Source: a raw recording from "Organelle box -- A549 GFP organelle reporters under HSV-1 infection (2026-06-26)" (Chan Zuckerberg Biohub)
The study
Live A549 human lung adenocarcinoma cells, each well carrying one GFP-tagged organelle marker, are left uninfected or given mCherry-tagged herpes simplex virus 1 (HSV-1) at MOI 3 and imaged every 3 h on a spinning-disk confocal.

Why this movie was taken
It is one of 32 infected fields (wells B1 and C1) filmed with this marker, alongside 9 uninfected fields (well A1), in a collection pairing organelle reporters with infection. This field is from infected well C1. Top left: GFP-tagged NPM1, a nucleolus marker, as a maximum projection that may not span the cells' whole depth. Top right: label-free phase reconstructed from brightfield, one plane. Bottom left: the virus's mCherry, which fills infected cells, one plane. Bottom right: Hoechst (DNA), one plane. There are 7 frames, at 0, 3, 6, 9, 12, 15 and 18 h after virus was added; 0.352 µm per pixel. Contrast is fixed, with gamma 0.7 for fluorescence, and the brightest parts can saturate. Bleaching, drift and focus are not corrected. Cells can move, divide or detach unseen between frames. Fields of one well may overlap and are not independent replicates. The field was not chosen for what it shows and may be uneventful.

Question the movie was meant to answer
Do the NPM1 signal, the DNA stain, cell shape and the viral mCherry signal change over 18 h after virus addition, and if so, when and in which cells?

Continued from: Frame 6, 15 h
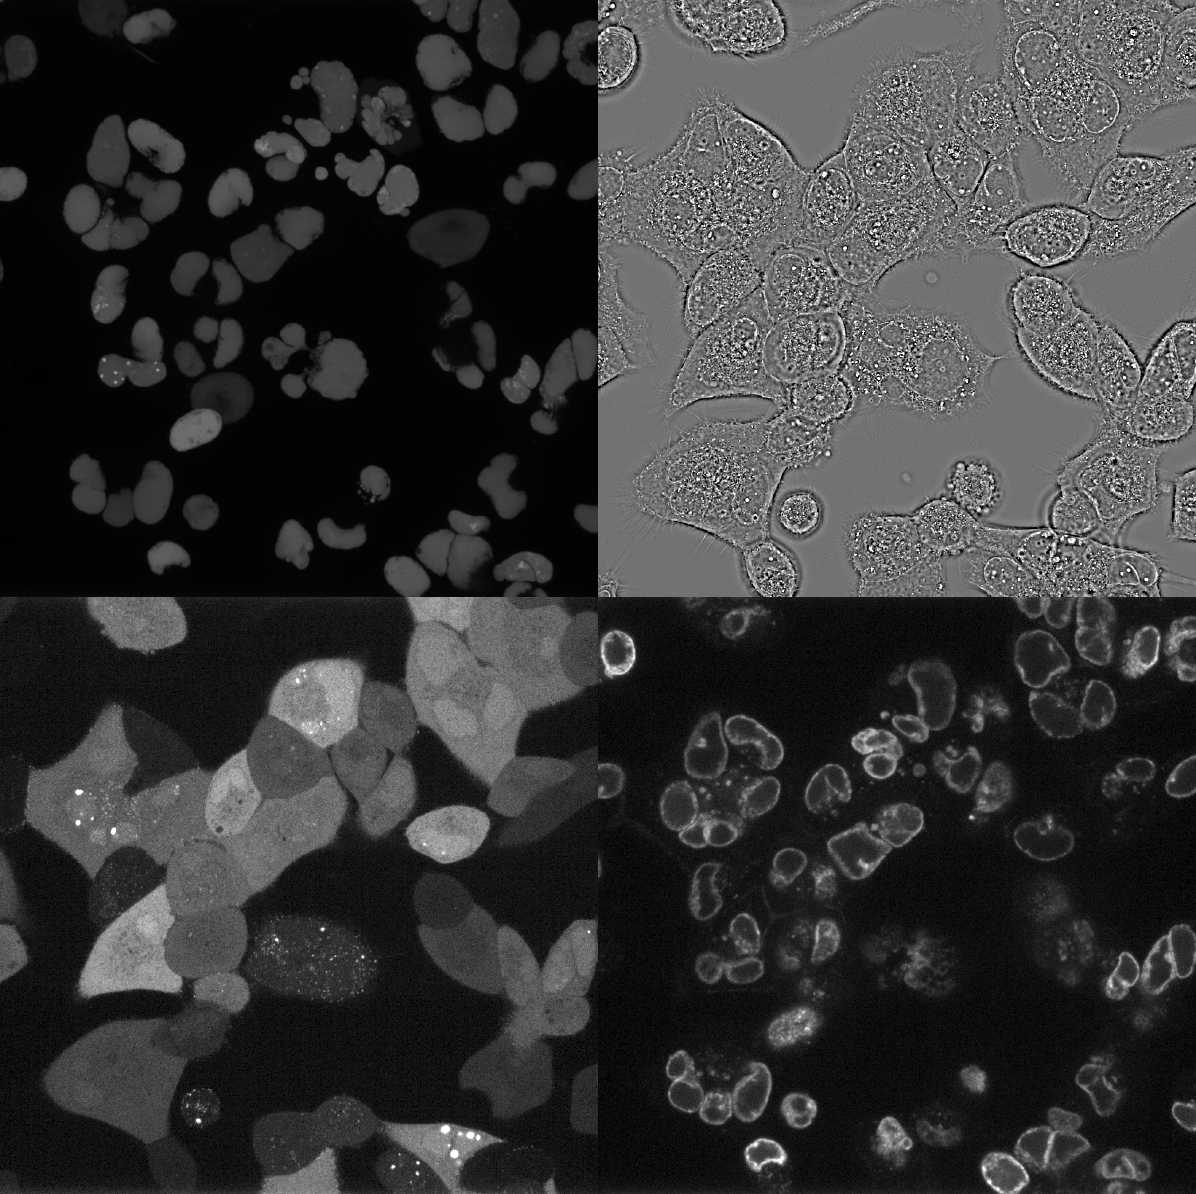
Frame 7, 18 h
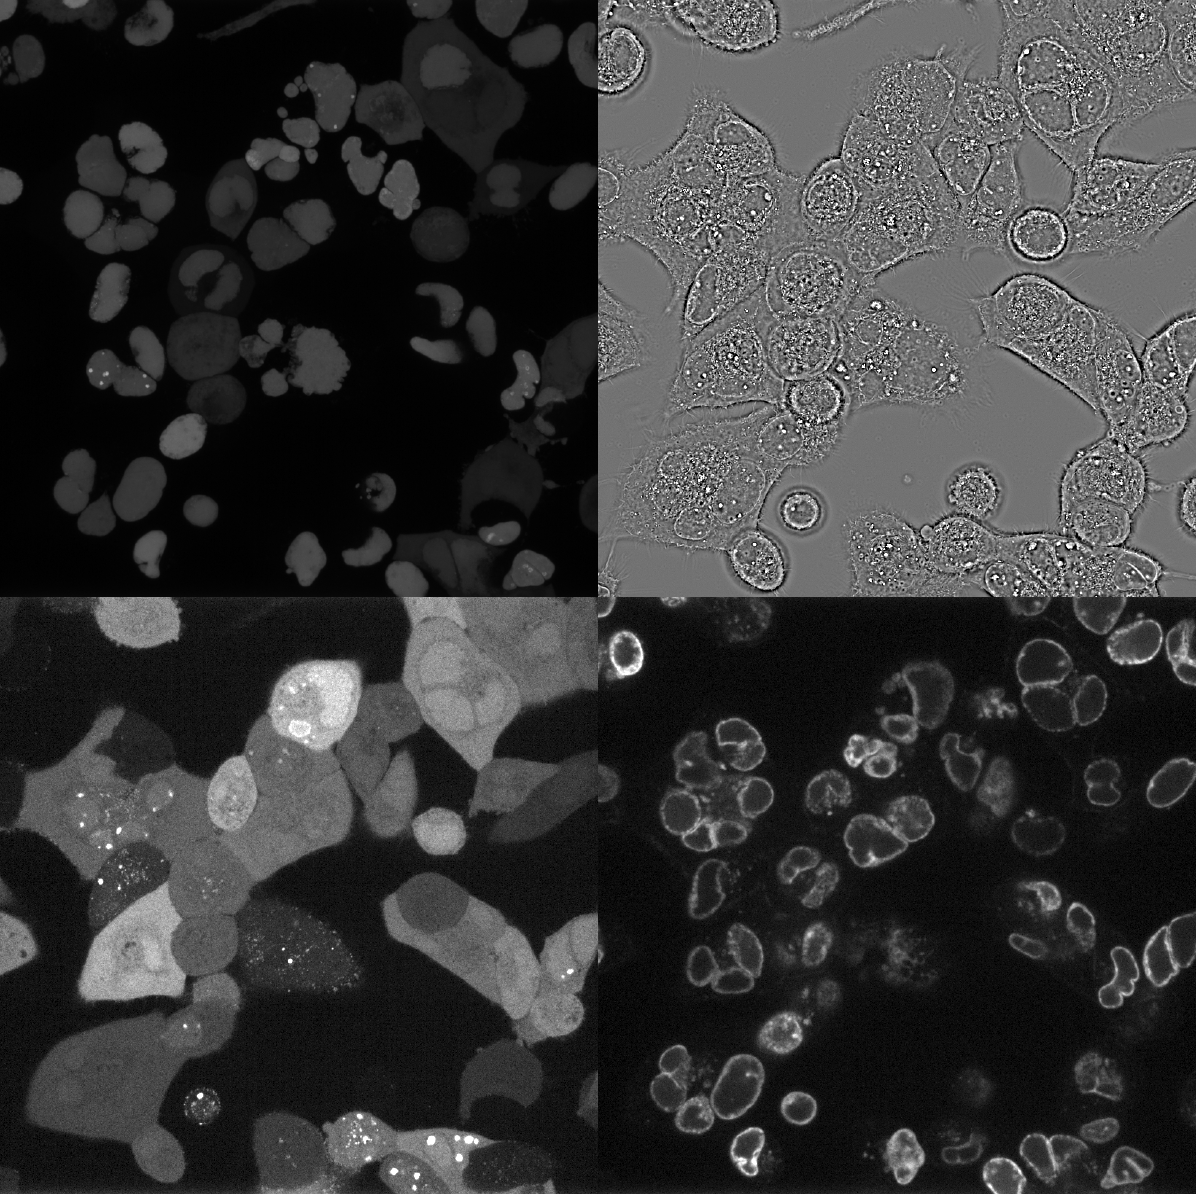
Failure of nuclear containment is now the main change. By 15 h it affected a few cells. Now NPM1 fills about ten, including the large multinucleate cell at the upper right and several in the central column; the petal-nucleus cell near the top goes from a faint to a strong leak. Nuclear NPM1 dims as it spreads, as redistribution would predict.

The multinucleate cell is the most telling. All three of its nuclei held NPM1 at 15 h. Two now match the cytoplasm, while the third remains more than twice as bright, and all three keep Hoechst rims. Because they share one cytoplasm, nuclei probably rupture one by one, rather than import failing across the cell, and the envelope becomes permeable before chromatin disperses.

Leakage does not simply track mCherry: a rounding cell at the lower right leaks with weak signal, while a brighter cell left of the central column keeps NPM1 in its nuclei with residual specks. The oval leaking cell has rounded up. Bright puncta, inside nuclei and out, have multiplied in a lower-edge cell whose mCherry also rose sharply.

Hoechst rims reappear in the right-hand pair, so the blur at 15 h was probably focus. The blebbed cell now shows at most a trace of mCherry.

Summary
HSV-1 takes over the A549 nucleus, and three markers followed that here: NPM1 for nucleolar organisation, Hoechst for host chromatin and mCherry for viral expression. At 0 h most cells were flat, with filled chromatin and bright nucleoli, though some nuclei were already lobed, fragmented or diffuse for NPM1. One cell with cytoplasmic NPM1 recovered nuclear NPM1 by 6 h, after an abnormal division or a repaired rupture. At 6 h the layer had contracted, mCherry appeared faintly, and nearly half of nuclei had chromatin rims. By 9 h mCherry covered about a third of the field and most nuclei were rimmed. Nuclei without nucleolar contrast rose from none at 0 h to 9% at 3 h, 35% at 9 h, 50% at 12 h and 80% at 18 h. Expanding replication compartments probably displaced chromatin, although viral DNA was not labelled. Two cells leaked NPM1 faintly at 9 h and one cleared it; from 15 h, and in about ten cells by 18 h, NPM1 filled the cytoplasm, often while chromatin rims persisted. Some cells rounded; others stayed attached and spread.

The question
All four readouts changed. Contraction was evident at 6 h and rounding in some cells at 15–18 h. mCherry was first detectable at 6 h, widespread at 9 h and mostly brighter by 15–18 h, at very uneven levels between cells. Rims and NPM1 dispersal rose with mCherry across the field but only loosely cell by cell; the clearest cases are a central cell between 9 and 12 h and a right-hand pair between 12 and 15 h. Some nuclei lost NPM1 contrast before detectable mCherry. Two uninfected fields showed no mCherry, no uniform nuclei at any time, few rims and a layer that filled in rather than contracted, while two other infected fields, one from another well, followed the same course. The changes therefore belong to infection. The movie answers when clearly, but in which cells only partly: cells moved between frames, and the single Hoechst plane missed some nuclei.

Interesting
1. NPM1 entered the cytoplasm at 15–18 h while Hoechst rims remained, and mCherry level did not predict which cells leaked. In one cell with three nuclei, two equalised with the cytoplasm while the third kept its NPM1, which favours rupture nucleus by nucleus over a cell-wide import failure. Uninfected cells also show cytoplasmic NPM1 around mitosis, but with condensed chromosomes or re-forming nucleoli. I am confident of the redistribution, moderately of the cause. A nuclear-localised reporter, a lamin marker and faster imaging would test it.

2. mCherry puncta began inside nuclei: all the bright ones at 6 and 9 h, in the giant, the vacuolated cell and others, and only later in the cytoplasm too. That argues against lysosomes and for viral assemblies, or aggregates of a tagged viral protein like those described for capsid protein VP26 [PMC3432071]; the tag used here is not stated. The location is clear, the identity unknown. Capsid staining would test this.

3. Nuclei around the left-hand giant stood in a ring by 15 h, and mCherry borders with a neighbour looked weak by 18 h. Cell fusion is possible, but the giant was multilobed beforehand and overlap could mimic it, so my confidence is low. A membrane dye, or mixing differently labelled cells, would show whether contents merge.

